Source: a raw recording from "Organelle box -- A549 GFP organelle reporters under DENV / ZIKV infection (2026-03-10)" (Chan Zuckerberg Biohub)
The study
Live A549 human lung adenocarcinoma cells, each well carrying one GFP-tagged organelle marker, were imaged in 3D every 6 h on a spinning-disk confocal in two uninfected wells, a Dengue-infected well and a Zika-infected well.

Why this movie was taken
It is one field of many in a systematic collection, not chosen for what it shows. It comes from Dengue well C3 (16 fields with this marker); comparison fields are uninfected (A3, B3) and Zika (D3). Left: GFP-tagged ACTB, marking the actin cytoskeleton, as a maximum projection that may not span the cells' whole depth. Right: one plane of label-free phase, reconstructed from brightfield. There are four frames, at 0, 6, 12 and 18 h after the first; virus was added a few hours before filming, exact delay and dose not given. Scale 0.353 µm per pixel. GFP is shown at gamma 0.7 with fixed contrast, and the brightest parts can saturate. Bleaching, drift and focus are uncorrected. No channel reports which cells are infected, and cells can move, divide or detach unseen between frames. Fields of one well may overlap and are not independent replicates.

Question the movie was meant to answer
Do actin distribution, cell shape or cell number change over 18 h in a Dengue-infected well, and does any change differ from the uninfected and Zika wells?

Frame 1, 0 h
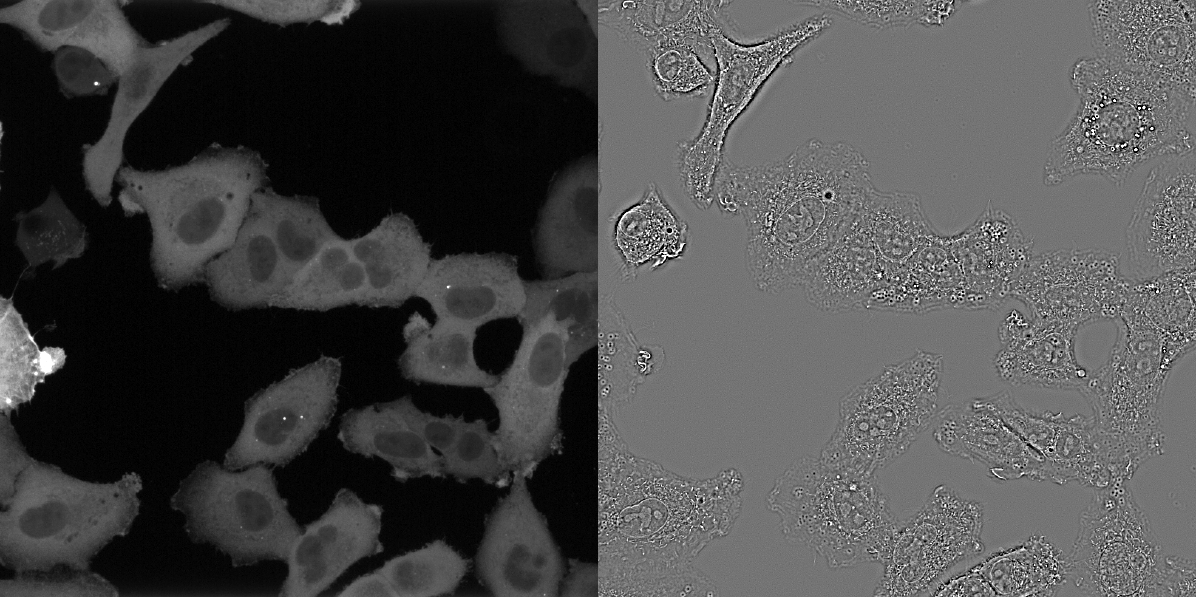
A549 cells are lung-derived epithelial tumour cells that crawl, spread and form loose islands. They do this by cycling β-actin between soluble monomers and filaments, which form the cortex, push out ruffles and spikes, and anchor cell contacts. Here most ACTB-GFP fills the cytoplasm diffusely and is weaker over the nuclei, with few stress fibres. Much of it is therefore probably unpolymerised, though actin-GFP labels monomers and filaments alike, which hides thin filaments (PMC4769141), as does a projection. Filament-rich structure shows mainly as small spikes and ruffles along free edges.

Dengue virus enters by endocytosis and replicates on ER membranes, usually over many hours. In another cell line it rearranged F-actin within an hour of addition and again, in antigen-positive cells, from one day on (PMC2930870), so the experiment asks whether infection later alters actin, shape or cell number here.

At this point most cells look healthy: they are flat and attached, with clear nucleoli in phase. Several outlines hold two or more nuclei, either closely packed neighbours or multinucleate cells. Reporter level varies widely. A vesicle-rich cell at upper right is obvious in phase yet has almost no ACTB-GFP, so GFP alone undercounts cells. One cell at the field edge is far brighter, with a fibrous cortex and an intense protrusion, and a thin strand runs from it toward a dim, compact, punctate cell. These extremes probably reflect uneven expression or stress. Bright dots in a few others may be actin aggregates. None of this identifies infection, and virus was already present, so this is not an uninfected baseline.

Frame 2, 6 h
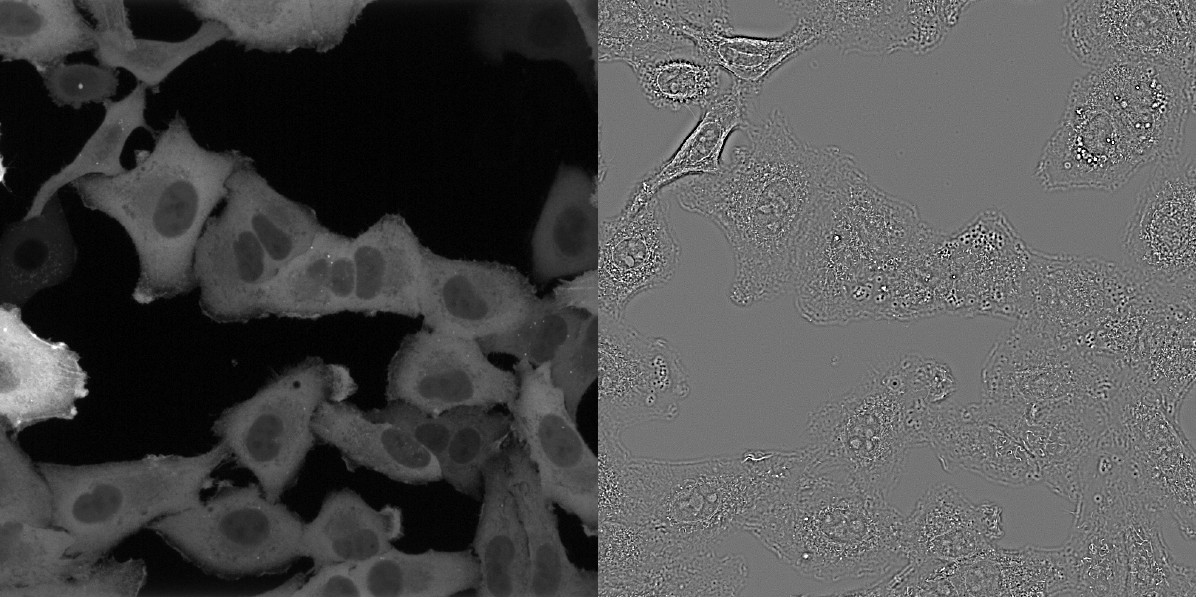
The cells are still remodelling their actin and spreading, with no sign of collapse six hours on. Together they cover about 73% of the field in phase, up from about 60%, partly by entering from outside. The lower-left cell has stretched toward its neighbours, where spikes and thin retraction-like strands bridge the remaining gap. Such reach probably combines actin polymerisation at the front with adhesion and myosin pulling behind.

The very bright cell, now more fully in view, has replaced its intense knob with a broad edge carrying ACTB-GFP-rich bundles, so the knob was probably a transient ruffle or bleb. The dim, compact cell has flattened, which weakens my earlier suggestion of stress, though its puncta persist.

Where one spindle cell lay at upper left, two narrow cells now meet. Division is plausible, but so is migration. The nearly unlabelled vesicle-rich cell at upper right has changed too: its refractile vesicles, similar in size and abundance, no longer ring one nucleus but lie in two groups, one around a clear nucleus and the other around what is probably a second. It may have divided or been joined by a neighbour. The vesicles could be lipid droplets or vacuoles, and are not specific to Dengue.

ACTB-GFP remains mostly diffuse, without widespread rounding or obvious cell loss. Ordinary A549 motility could explain all this, so no infection effect can be assigned.

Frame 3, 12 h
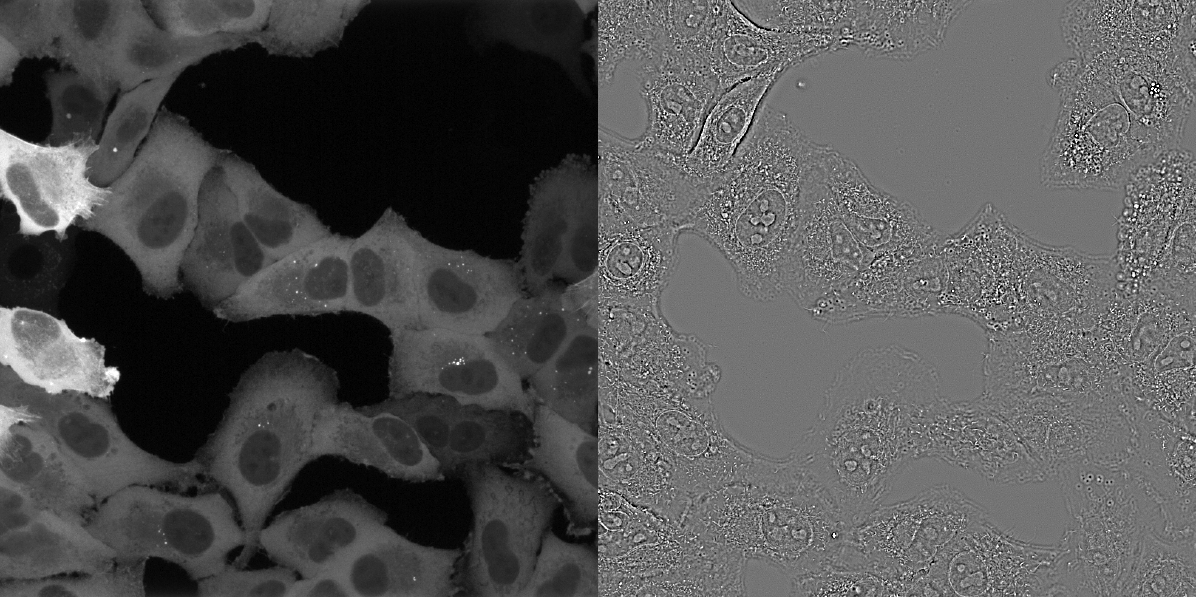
The cells keep crawling and closing ranks, with no net loss. The lower-central cell has polarised: it now pushes a broad, thin lamella into the gap, dim in ACTB-GFP and faintly ridged in phase, while its opposite end narrows to a tail. Branched actin assembly probably drives the front and myosin the rear. The lower of the two narrow upper-left cells has pulled in its long tail.

A second very bright cell, only a sliver at the field edge at 6 h, has moved in with a spiky margin, and another tip appears below. These cells spread and move, so uneven reporter expression is a simple explanation for their brightness, though it does not exclude stress. The original bright cell has narrowed and again carries an intense knob, suggesting recurrent ruffling or blebbing. A cell of ordinary brightness at the right edge is also fringed with small knobs, so such edges are not confined to the brightest cells.

ACTB-GFP puncta stand out in more cells, about 4 per 1000 µm² of cell area compared with 3 at 6 h. They could be actin aggregates, actin around vesicles or autofluorescent lysosomes. At upper right, two nuclei with clear envelopes now lie about 17 µm apart, each with vesicles clustered on its outer side, so there are probably two cells, or one binucleate cell, where one nucleus was seen at 0 h. Neither change identifies Dengue without the comparison wells.

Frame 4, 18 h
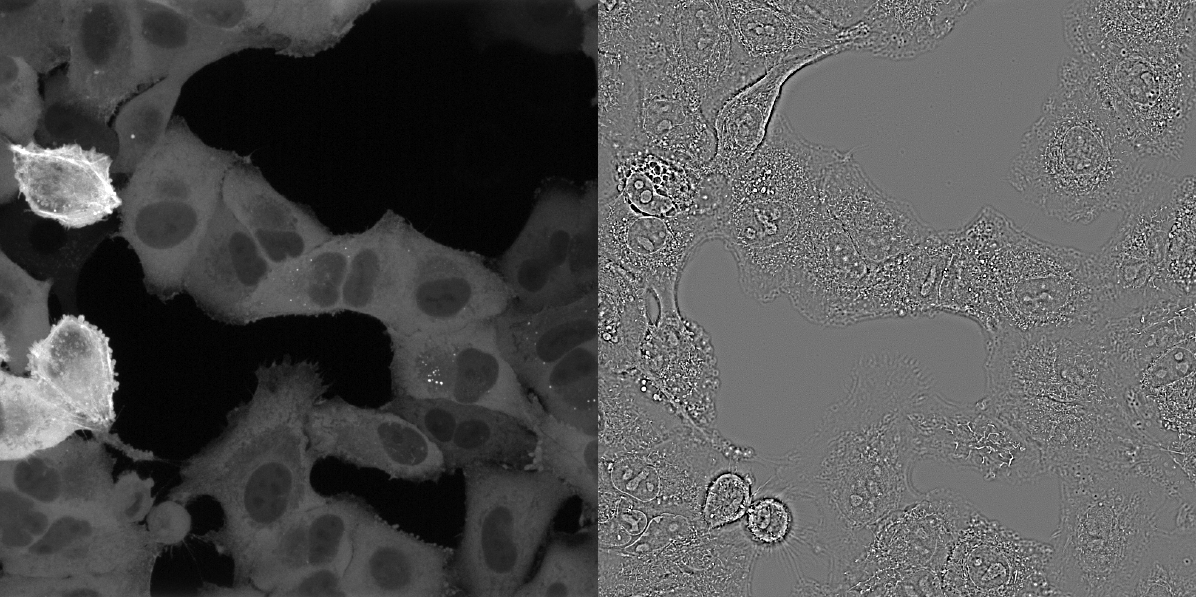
The epithelial cells keep remodelling, and two have now rounded up. At lower left, among cells that lay spread at 12 h, two touching rounded cells stand tall in phase, ringed by retraction fibres. Late mitosis is the likeliest reading: a mitotic cell stiffens its actomyosin cortex, then a contractile ring splits it. In support, one partner has a bar about 10 µm long and 3 µm wide that excludes ACTB-GFP and lies roughly across the axis joining the two, as a telophase chromatin plate would. Paired detachment or early death is less likely but not excluded, since the division itself fell between frames. Similar rounded pairs occur in the uninfected wells.

The upper very bright cell has become compact, with ACTB-GFP concentrated in thick cortical bundles, and looks strongly vacuolated in phase, so it may be stressed. The original bright cell has lost its single large knob, and its edge now bears bundles and many small knobs, probably blebs or retracting ruffles, without clear shrinkage. The tip seen below it at 12 h has advanced into a broad, diffusely bright cell.

The lower-central cell's smooth lamella has narrowed into a spiky, ribbed front, suggesting its advance stalled or partly withdrew. The gap stays open. At upper right the two nearly unlabelled cells have moved apart, their nuclei now about 30 µm from each other, and most of their refractile vesicles are no longer visible; they may have been consumed or dispersed, or lie outside the phase plane.

Most cells remain spread with diffuse ACTB-GFP and no widespread loss. This field therefore shows no clear Dengue effect.

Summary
A549 epithelial cells move and hold together by cycling β-actin between soluble monomers and filaments: branched assembly pushes lamellae forward, while myosin contracts the cortex and rear. Throughout, ACTB-GFP stayed mostly diffuse, with filament-rich spikes and ruffles at free edges. At 0 h the cells formed loose islands with wide gaps. By 6 h they had stretched and bridged some gaps, and one very bright cell had swapped a knob for a broad, bundled edge. At 12 h the lower-central cell pushed out a broad lamella, a second very bright cell had moved in, and ACTB-GFP puncta stood out in more cells. At 18 h that lamella had become narrower and spiky, one very bright cell was compact, bundled and vacuolated, another had knobs and bundles along its edge, a third had moved in, and two touching cells had rounded up, probably in late division. A nearly unlabelled, vesicle-rich cell showed one nucleus at 0 h; two nuclei were clear by 12 h and separate cells by 18 h, when most vesicles had gone from view. Cells covered about 60, 73, 78 and 80% of the field in phase, through spreading, entry from outside and probably division.

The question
The movie answers the question partly. Individual cells changed shape and edge actin over 18 h, but most kept diffuse ACTB-GFP and stayed attached. I see no widespread rounding and no net cell loss; cell number seems to rise modestly, although entry and division cannot be separated at 6 h intervals. Two other Dengue fields and single fields from each uninfected well and the Zika well give a limited comparison. Phase coverage rose from 56 to 72% and 56 to 73% in the Dengue fields, 57 to 80% and 54 to 71% in the uninfected fields, and 49 to 59% in the Zika field. Very bright cells, rounded pairs and ACTB-GFP puncta also occur without infection; puncta density there (about 4 to 7 per 1000 µm²) is no lower than here (2 to 4). No Dengue-specific change in actin, shape or cover stands out. In one other Dengue field a very bright spread cell was replaced by a bright sphere and scattered fragments, probably a death, but single events cannot be assigned to virus. So few fields cannot exclude a modest effect, and nothing shows which cells are infected.

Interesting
1. Thick cortical bundles appear in some of the brightest ACTB-GFP cells, and at 18 h one also looks vacuolated in phase. Actin-GFP is known to stiffen mesenchymal stem cells (PMC4769141), so excess tagged actin may alter the cortex. However, equally bright cells in the two uninfected fields stayed smoother and flat, and small edge knobs also occur on ordinary cells here, so reporter level alone probably does not explain it; contraction or stress may. I have low confidence in the cause. Testing it needs bundling scored against GFP level in many fields of every well, with phalloidin and a death dye.

2. One cell right of centre gathers bright ACTB-GFP puncta beside its nucleus at 12 and 18 h. They could be actin on endosomes, aggregates or autofluorescent lysosomes; my confidence in their identity is low. LAMP1 and phalloidin staining, untagged controls and Dengue NS3 or dsRNA staining would separate these.

3. The dim cell in the lower right-centre keeps two closely paired nuclei at all four times. Failed cytokinesis or fusion could produce this, as could overlapping cells; the pair left of centre shows a border between its nuclei by 12 h, so those are probably neighbours. A very bright uninfected cell also keeps two nuclei for 18 h, so binucleation need not reflect virus. I am fairly sure the pairing persists but unsure of binucleation. A membrane marker with faster nuclear imaging would test it.

